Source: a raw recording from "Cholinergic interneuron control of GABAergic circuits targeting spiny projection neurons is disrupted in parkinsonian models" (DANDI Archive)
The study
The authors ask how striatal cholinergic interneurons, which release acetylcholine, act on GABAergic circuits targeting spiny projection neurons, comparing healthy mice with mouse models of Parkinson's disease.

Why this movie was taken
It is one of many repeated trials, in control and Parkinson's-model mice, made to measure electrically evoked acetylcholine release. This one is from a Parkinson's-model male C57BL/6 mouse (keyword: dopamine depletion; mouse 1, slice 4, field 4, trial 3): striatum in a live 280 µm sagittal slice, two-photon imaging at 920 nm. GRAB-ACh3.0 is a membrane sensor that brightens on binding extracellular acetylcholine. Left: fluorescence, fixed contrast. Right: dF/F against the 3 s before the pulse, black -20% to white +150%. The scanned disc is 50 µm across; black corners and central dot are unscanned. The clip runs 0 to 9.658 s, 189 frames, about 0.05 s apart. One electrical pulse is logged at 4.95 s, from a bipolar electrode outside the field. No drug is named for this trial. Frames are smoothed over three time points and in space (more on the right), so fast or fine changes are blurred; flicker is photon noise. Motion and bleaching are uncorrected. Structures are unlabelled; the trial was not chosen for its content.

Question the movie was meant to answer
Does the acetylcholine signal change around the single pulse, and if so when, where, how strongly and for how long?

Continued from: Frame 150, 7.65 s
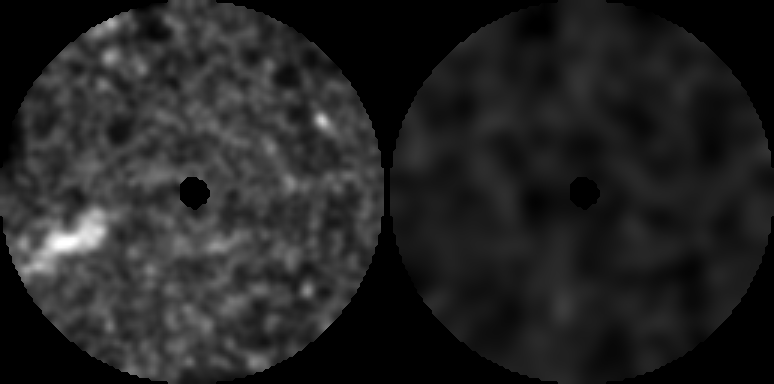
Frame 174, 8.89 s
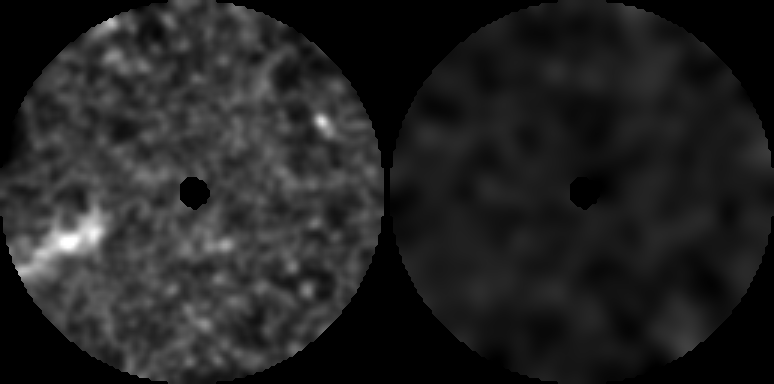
The striatal neuropil stays at its resting acetylcholine signal from about 2.7 to 3.9 s after the pulse, with no late release visible above the noise. GRAB-ACh3.0 dF/F averages about -2 to -3% across the disc. The gentle, even decline continues the slide seen before the pulse, which fits bleaching better than a pause in acetylcholine release. A small raised patch beside the unscanned centre at 8.68 s is absent about 0.2 s before and after. Another, near the rim at 8.89 s, is similarly faint and is probably noise too unless it persists.

The quiet period is now several times longer than the main transient, so the pulse appears to have evoked a single transient rather than repeated network discharges. A recovered signal does not mean recovered release capacity, however. In other slice work, a second pulse soon after the first often releases less acetylcholine, through autoreceptor inhibition or reduced vesicle availability; only another pulse could test that here. Nor can this trial alone show whether dopamine depletion altered the size or duration of the response.

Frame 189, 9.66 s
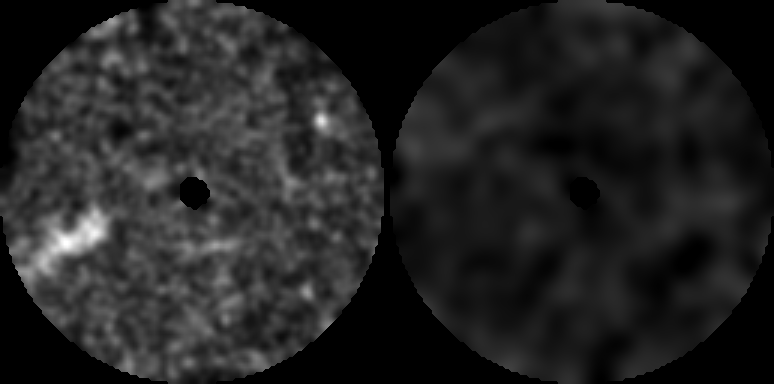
The striatal neuropil ends the trial at its resting acetylcholine signal, 4.7 s after the pulse, with no late release. GRAB-ACh3.0 dF/F averages about -3% across the disc, as slow bleaching would leave it, and the faint patch near the rim at 8.89 s is gone by 9.04 s, so it was probably noise. The slightly stronger mottling in the last frame keeps no pattern from 9.56 s and fits flicker.

The single pulse therefore evoked one field-wide transient: it crested within about 0.1 s at a field average near 47% and 80-100% dF/F in the strongest neuropil, fell to about half by 0.25-0.3 s after the pulse, and sank into the visible noise by about 0.8 s, leaving a residue of a few percent for roughly 2 s. That is probably a synchronized discharge of cholinergic axons, cleared locally by acetylcholinesterase, with sensor unbinding stretching the visible tail.

The transient also gives a yardstick: a spontaneous release of similar size should have been obvious, and none appeared before or after. Smaller, asynchronous release remains possible.

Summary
Striatal cholinergic interneurons spread dense axons through the neuropil, where acetylcholinesterase limits how long released acetylcholine lasts. From 0 to about 4.8 s, GRAB-ACh3.0 showed no release above the noise, only an even slide of a few percent that fits bleaching; tonic acetylcholine and scattered spikes would be hidden. Around the pulse logged at 4.95 s, the sensor brightened across most of the neuropil, cresting at about 4.98-5.03 s. The trace looks like one brief, nearly synchronous discharge of many axons, probably excited directly by the electrode, although recruited inputs could contribute.

The signal was falling by 5.09-5.14 s, neared half its crest by 5.19-5.24 s, averaged about 7% at 5.45 s and was hard to see by about 5.75 s. Strong and weak regions largely kept their places during the fall, which fits local clearance better than spread between regions. Acetylcholinesterase probably removed the transmitter, with sensor unbinding lengthening the tail; a residue of a few percent lasted until roughly 7 s. No clear second wave or field-wide dip beyond the bleaching slide appeared through 9.66 s.

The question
Yes: the acetylcholine signal rises once, around the pulse. It is flat at 4.26 s, faintly raised at 4.88 s (probably because smoothing mixes in the next scan), and crests at 4.98-5.03 s. The field averages about 47% dF/F at its crest; the strongest neuropil reaches roughly 80-100% and the weakest quarter about 20%. The rise covers most of the disc, with only about 20-25% along the bright elongated structure. The centre appears to lead the rim, but other trials show the same order, so this is probably scan order. The signal roughly halves by 0.25-0.3 s after the pulse, is hard to see in single frames by about 0.8 s, and keeps a residue of a few percent to about 2 s (5.09, 5.45, 5.75 and 6.42 s).

For this trial the answer is clear on occurrence, extent and approximate duration, but partial on exact onset, true peak and fine location, because smoothing blends neighbouring scans. The length of the faint tail depends on how bleaching is modelled, and the movie cannot show an effect of dopamine depletion.

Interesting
1. The neuropil responds unevenly even after scan timing stops explaining it (5.03-5.14 s). Release-site density, sensor level or background could differ. I am fairly sure of the broad pattern, unsure of the cause. Average repeated trials, apply saturating acetylcholine to map sensor capacity, then stain for cholinergic axons.

2. The bright elongated structure reaches less than half the dF/F of its neighbours, yet brightens by a broadly similar absolute amount, with the same timing. It could be autofluorescent, or carry internal or unresponsive sensor, under or over normally responding neuropil, so low local acetylcholine need not follow. I am confident of the weak dF/F, unsure of its identity. Compare its emission spectrum with sensor-free tissue, and test it with saturating acetylcholine.

3. The evoked burst leaves no clear rebound or pause, although the fall stalls briefly at 5.50-5.60 s, within the range of noise. Cholinergic firing may continue unchanged, or a pause may be hidden by low resting sensor occupancy. I am confident that no large later event appears, but not about firing. Average repeated trials to test the stall, record interneurons during the pulse, and lower tone with tetrodotoxin or block the sensor with a muscarinic antagonist to reveal the tonic signal.

